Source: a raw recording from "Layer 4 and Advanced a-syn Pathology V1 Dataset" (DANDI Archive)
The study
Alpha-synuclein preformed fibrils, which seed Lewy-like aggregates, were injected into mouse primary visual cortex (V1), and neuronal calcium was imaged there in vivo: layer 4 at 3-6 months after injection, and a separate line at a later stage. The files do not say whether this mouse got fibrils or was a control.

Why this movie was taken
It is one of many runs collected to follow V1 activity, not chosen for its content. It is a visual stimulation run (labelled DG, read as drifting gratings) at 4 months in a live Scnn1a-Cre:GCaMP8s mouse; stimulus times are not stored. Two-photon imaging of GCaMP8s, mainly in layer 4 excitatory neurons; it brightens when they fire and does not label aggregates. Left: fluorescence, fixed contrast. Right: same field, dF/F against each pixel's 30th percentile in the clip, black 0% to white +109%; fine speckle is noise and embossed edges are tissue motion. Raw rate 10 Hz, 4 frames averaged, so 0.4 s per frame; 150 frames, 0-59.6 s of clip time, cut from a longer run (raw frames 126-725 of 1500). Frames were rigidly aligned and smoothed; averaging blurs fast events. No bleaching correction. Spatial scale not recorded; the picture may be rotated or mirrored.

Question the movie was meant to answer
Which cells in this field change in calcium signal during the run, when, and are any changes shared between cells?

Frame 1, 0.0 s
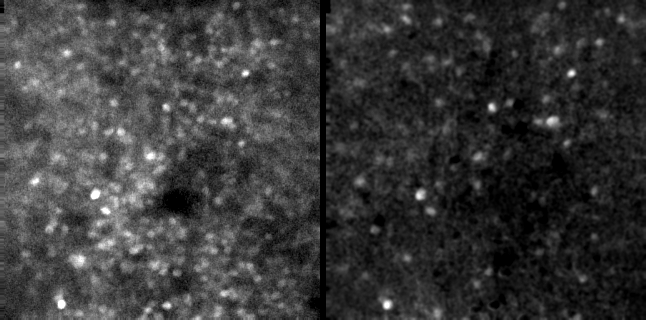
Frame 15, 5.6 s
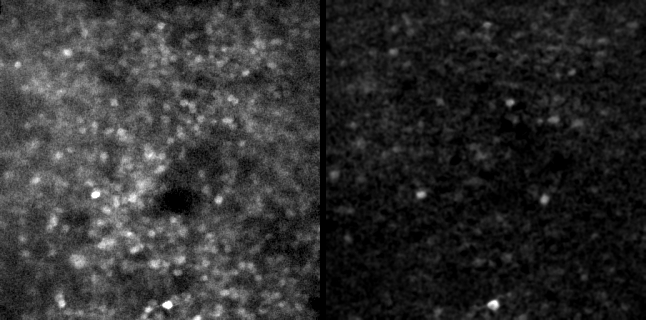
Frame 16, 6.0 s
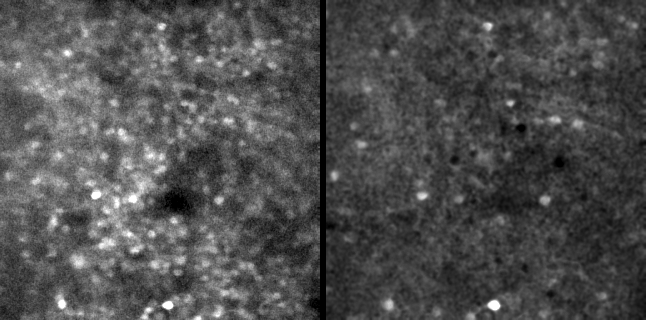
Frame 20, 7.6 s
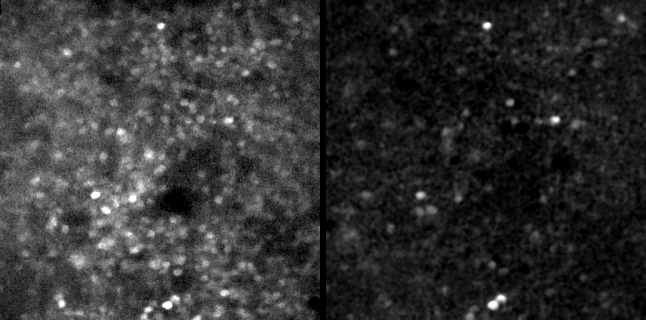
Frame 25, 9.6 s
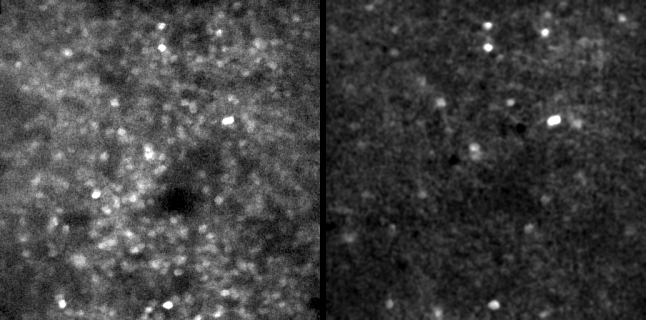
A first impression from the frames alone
Neurons that later fire together read at or below their own baseline together beforehand. Seen: in the close-ups, the dark spots of the first 15 s fall on the positions of the later trio. The two pair positions are dark at 0.0 s, the right one again at 6.0, 8.4 and 9.6 s, and the third cell's position is dark at 0.0 and 15.2 s. At 27.2 s the dark spots match the left pair member and the fourth neuron to the left. Those two are both bright near 49-51 s. My notes treated the dark spots only as cells that did not join. They may be a hidden group: members share low periods as well as active ones. Inference: the group could be jointly suppressed, or raised in resting calcium later, or it could simply lie out of the imaged plane early and enter it after about 16 s. The right member is active from about 16 s while the left is still dark at 27.2 s, so one single plane change does not explain all of it.

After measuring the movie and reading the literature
Dark spots mostly come from baseline and background
Three nerve cells look like dark holes early in the movie, but two of the three are then no darker than in their later quiet moments; the spots come mostly from how the resting level was calculated plus a brighter background, and joint suppression was not shown.

What could not be tested comes first. With no stimulus times, spikes or z-stack, and a clip of 600 of 1500 raw frames, inhibition cannot be measured, and one cell of the group remains unexplained.

The question was whether V1 neurons that fire together late are jointly low beforehand. Three of the four named cells (R, L, T) do carry early dark spots, ranking 1st, 2nd and 6th deepest of 188. The fourth, F, is bright early and dark only near 27 s. Many other cells darken too, 12 in frame 16.

The processing can produce such spots. Zero is each pixel's 30th percentile within this excerpt, so a cell active later has a raised zero; a different excerpt would move it. The panel cuts off at 0%, so holes show only when the surround is bright, as early and at 27 s: at 47-60 s, 30 cells have holes in recomputed data and the panel shows one. Averaging four frames blurs but would not create 15 s of darkness.

My first test, zero from the early seconds, is partly circular. The stronger test compares early level with each cell's later quiet floor. L (+0.4%) and T (+11.3%) are not below it; R is, by 19%. Of 14 early-dark cells, 3 lie more than 5% below their later floor by ratio, 1 by subtraction. So artefact plus bright surround explains two of the three early-dark cells well. R is quiet early and active in 98% of later frames; whether it was suppressed or later stayed active is open.

Shared low periods are unexceptional: 0 of 6 pairs exceed the 82nd percentile of distance-matched pairs, and all three cells are low together in 3 of 38 frames, p=0.13. Bodies are visible while dark, and local structure holds to 28 s, with slow decline later.

One result runs against me. In a second run of the same field, R, L and T again read dark at 4-6 s, and L is 10.9% below its later floor. But 53 of 205 cells are below -12% then, with field median -8, so it is mostly field-wide. F does not share it. The trio's correlation there is unremarkable after common-mode removal. Late co-activity in the main clip is real, strongest for L-T (0.82).

The record is silent and no source paper was found. F0 choice altering dF/F is known (PMC8032960); V1 inactivation groups exist (PMC11015011) but are not shown here. Verdict: mostly a baseline artefact; group suppression unsupported.

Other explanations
1. Joint suppression of a hidden group (about 6%). Tests needed: level below quiet floor; dips shared beyond distance-matched pairs; repeat; stimulus timing or spikes. First: 1 of 3 cells passes (R; L +0.4%, T +11.3%). Second: 0 of 6 pairs above the 82nd percentile for low-frame overlap under any of three neuropil coefficients; all three are low together in 3 of 38 early frames (frames 1-3), null 1.21, p=0.13. Third: in rec_16239014, 3 of 3 read -14 to -17 at 4-6 s (8th-17th percentile of 205 cells; L 2nd percentile over 0-8 s), but the field median is -8 and 115 of 205 cells have their minimum in the first 8 s, against 27 expected. This partial repeat is against my reading, though field-wide. Fourth: cannot be run (no stimulus times, spikes or full run).
2. Axial shift (about 5% as main cause). Somata visible throughout; static-pixel correlation 0.967-0.982 between 0-2, 2-15 and 16-28 s, ceilings 0.969-0.994. Against dismissal: it falls slowly to 0.945 between first and last windows, so slow drift is possible; no z-stack.
3. R alone changes state: quiet early, then almost continuously active (about 9%, as the main account of the R spot). Compatible with the best explanation.
4. Neuropil dilution alone: contributes (L depth vs surround r=-0.70) but fails for quiet cells as a class.

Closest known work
Nearest opened: PMC8032960 (passages): the choice of F0 strongly changes dF/F interpretation, including negative values from falling fluorescence. Same: apparent negatives depend on F0. Differs: data from rats self-administering cocaine; includes astrocytes; not a V1 group. Nothing new is left beyond this instance.
PMC7815594 (passages): real negative deviations when tonically active neurons are inhibited, in zebrafish; same kind of signal, but here 2 of 3 early-dark cells are at or above their later floor.
PMC11015011 (passages): V1 onsembles and offsembles inactivated by stimuli. Same area and method, nearest to the proposed reading; it had visual stimulus information, absent here.
Not opened, abstracts only: PMC5519560 (V1 neuropil modulation is coherent across the field), PMC5823956 (neuropil contamination), PMC8643497 (alpha-synuclein cortical dysfunction).

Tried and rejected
'Baseline lift' (p30 minus p5) did not predict early depth (rho 0.05). Pure dilution rejected as sole cause. F0 from the early window was demoted as circular and replaced by a floor from later frames. Two earlier claims are narrowed: that holes shrink for all three (true for L and T, not R), and that the second run gives no support (R, L, T do read dark early there). One registration call failed and was redone; the first R ROI in the second run was off the soma and was corrected. Trio correlation there (mean 0.44, circular-shift p<0.001) falls to the 70th-71st percentile of distance-matched pairs after common-mode removal of ratio traces, 72nd-82nd with subtraction.

